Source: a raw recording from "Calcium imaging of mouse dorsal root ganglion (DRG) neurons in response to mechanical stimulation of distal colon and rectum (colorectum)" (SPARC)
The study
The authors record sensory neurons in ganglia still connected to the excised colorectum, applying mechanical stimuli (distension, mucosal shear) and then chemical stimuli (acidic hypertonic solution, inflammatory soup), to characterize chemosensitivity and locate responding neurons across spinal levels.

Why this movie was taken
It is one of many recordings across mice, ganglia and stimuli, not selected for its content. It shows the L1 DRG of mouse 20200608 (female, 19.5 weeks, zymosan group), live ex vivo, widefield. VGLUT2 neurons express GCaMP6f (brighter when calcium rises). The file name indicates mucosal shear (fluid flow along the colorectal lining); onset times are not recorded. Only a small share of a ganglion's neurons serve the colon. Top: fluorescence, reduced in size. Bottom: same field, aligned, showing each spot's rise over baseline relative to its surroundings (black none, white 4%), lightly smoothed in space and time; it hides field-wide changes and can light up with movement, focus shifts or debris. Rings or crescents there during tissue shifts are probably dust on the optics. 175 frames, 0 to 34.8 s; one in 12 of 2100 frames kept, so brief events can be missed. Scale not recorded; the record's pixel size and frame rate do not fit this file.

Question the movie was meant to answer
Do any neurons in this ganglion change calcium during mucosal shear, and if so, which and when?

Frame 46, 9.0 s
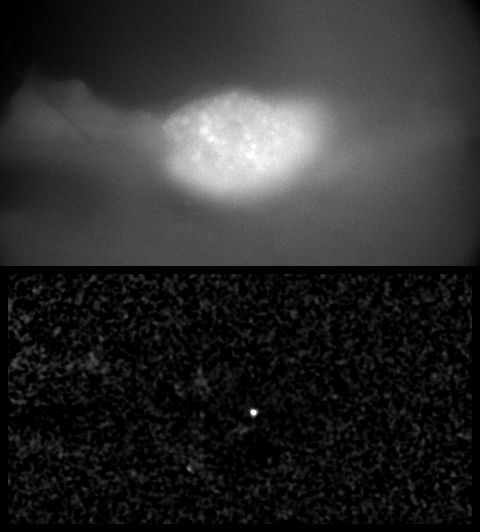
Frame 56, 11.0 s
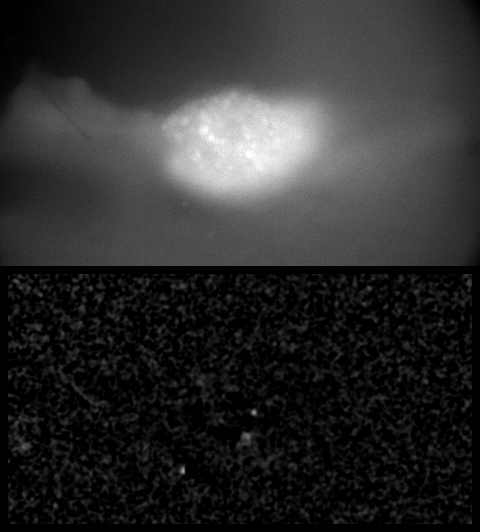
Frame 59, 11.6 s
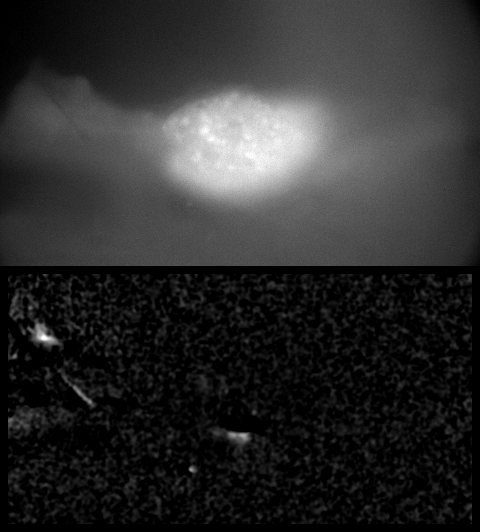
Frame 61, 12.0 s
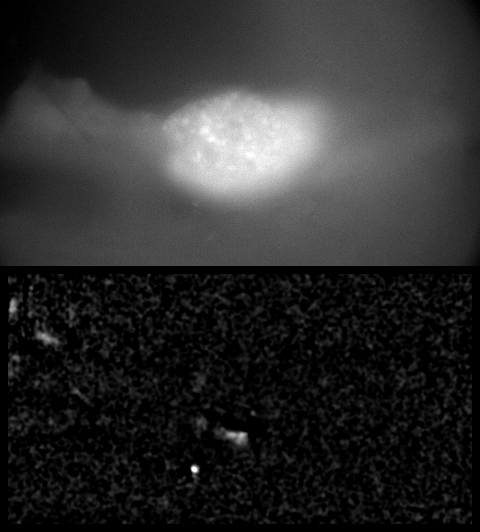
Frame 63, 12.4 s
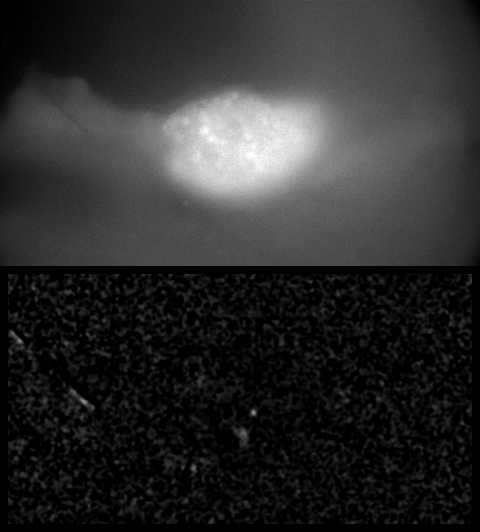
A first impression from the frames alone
One sensory neuron fires three long bursts at unequal intervals while nearly all its neighbours stay quiet. Frames: the soma is high from 7.8 to 10.4 s, 13.8 to 15.2 s and 26.8 to 29.4 s. It falls over a little more than a second each time and stays high at 14.4 s, when the tissue is still. Knowledge: GCaMP6f decays over about a second or less after brief firing, so plateaus of seconds need repeated spikes. Inference: this is intermittent bursting, with no single shear-locked response and no simple adaptation. The summary notes a soma at the same place active early in two distension recordings. Ongoing discharge, possibly raised by zymosan, is therefore a serious alternative to shear.

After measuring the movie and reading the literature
One gut-ganglion neuron fires in irregular bouts
In a spinal ganglion still wired to the mouse colon, one small nerve cell lit up in irregular bouts lasting seconds during one fluid-flow recording, but it was silent in the flow period of the only repeat and was already active at the start of one of two stretch recordings, so flow cannot be named as the cause.

The cause cannot be settled from these files: there is no stimulus log, no stimulus-free recording and no nerve block. What can be settled is that the spot is a real neuron, 1 cell in 1 ganglion of 1 mouse.

After registering the raw panel, a soma beside the bright neighbour is flat until 7.4 s and then shows three bouts above 3% (7.8-10.8, 12.8-15.8, 26.6-30.4 s), well above 200 random sites and visible in unprocessed frames. Shift and sharpness do not explain it, and the neighbour is uncorrelated once the background is independent.

The first reading needs correcting. The count depends on threshold: at 1.5-2% there are five or six bouts, so this looks like activity that waxes and wanes. Over half the soma's pixels are clipped in the plateaus, so flat tops say nothing about steady firing, though the unclipped rim confirms the bouts. 'Quiet neighbours' means no event of about 3%: injected spots of that size were found 60 of 60 times, but at 1.5% only 2 of 60. Several spikes per bout is inferred from the group's calibration of about 1.3 s per spike; at 5 frames per second I cannot count them.

Shear remains a live cause. The field moves at 6.2 and 30.0-30.2 s, first movements come at similar times in three other shear movies, and in the S1 shear movie all five active spots begin at or after 5.0 s. In the main movie 94% of active time lies between the two movements, but a circular-shift test gives p=0.074. 'No shear-locked response' is therefore too strong.

Against shear, the same soma has no active frame from 6 to 30 s in the only repeat. In Lyr1 distension it is active 79% of the time before 5 s, and in both distension runs it is mostly quiet after 16 s. Against ongoing firing, clear early discharge appears in only 1 of 4 recordings and might be left over from an earlier stimulus. I put ongoing discharge at about 48% and unreliable shear-modulated firing at about 43%, which is close to undecided. Zymosan is untested: the one saline movie measured, from another level and sex, had no active spots.

The record and the parts read of the group's papers describe evoked responses only. Ongoing DRG calcium activity is established in inflamed and, less often, control mice (PMC11017743). This is an ordinary single-cell case; its use is a caution against classifying an afferent from one trial per stimulus.

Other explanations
1. Shear-modulated firing, delayed and unreliable (about 43%). For: the window result above; first movements at about 5.4-6.6 s in three other shear movies, consistent with program-timed flow; in S1 shear all five active spots begin at or after 5.0 s, so flow onset near 5-6 s is plausible; a second soma brightens at 7.2-8.2 s. Against: the repeat shear run has no response; the window test is not significant; the second soma also fires at about 1 s and 16 s; timing is inferred from movement.
2. Reaction to colonic contraction or tissue pull (about 7%). For: movement at 11-12.2 s near the second bout. Against: no matching large movement at 7.8 or 26 s; gut not imaged.
3. Movement, focus or clipping artefact (about 2%). Against: see observation details.
4. Zymosan as a cause of ongoing firing: untested. The one saline movie measured (T13, other level, male) had no active spots, which is no comparison.

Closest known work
PMC11017743, opened, nearest: spontaneous calcium activity in DRG neurons of inflamed mice, 91.9% blocked by nerve lidocaine; 31.5% active after CFA against 10.2% in controls. Differs: L4, paw or joint, in vivo, GCaMP6s. What is left as new is only one example in an ex vivo gut-attached L1 ganglion, if it is ongoing firing at all.
PMC7991386, opened: same preparation and indicator, with afferent classes responding to shear and distension. Differs: evoked responses; no ongoing or unreliable unit in the parts read.
PMC6513768, opened: same approach in L5-S1; transients return in 1-2 s and sum above 0.5 Hz. Differs: no L1 or zymosan in the parts read.
PMC6824308 and PMC12362332: search hits only, not opened; colonic afferent sensitisation.

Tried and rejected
Movement or focus as the cause (rejected: weak correlations; neighbour -0.01 with independent background). Clipping as the cause of the bouts (rejected by the unsaturated rim), though it hides plateau shape. Lyr1 and Lyr2 as simultaneous two-camera recordings (not supported: soma trace correlations -0.08 for shear and 0.21 for distension). 'Exactly three bursts' (rejected: threshold-dependent). The (275,147) cell of Lyr1 shear as the same neuron (rejected: about 21 px away after alignment). Confinement to the presumed flow window (tested, p=0.074, undecided). Searches on zymosan (16, 21, 24), bursting colonic afferents (22), chemosensitive colorectal afferents (20) and colonic DRG imaging (25) gave no closer case in the hits returned. Not possible: all 2100 frames, logged flow times, no-flow runs, nerve block.

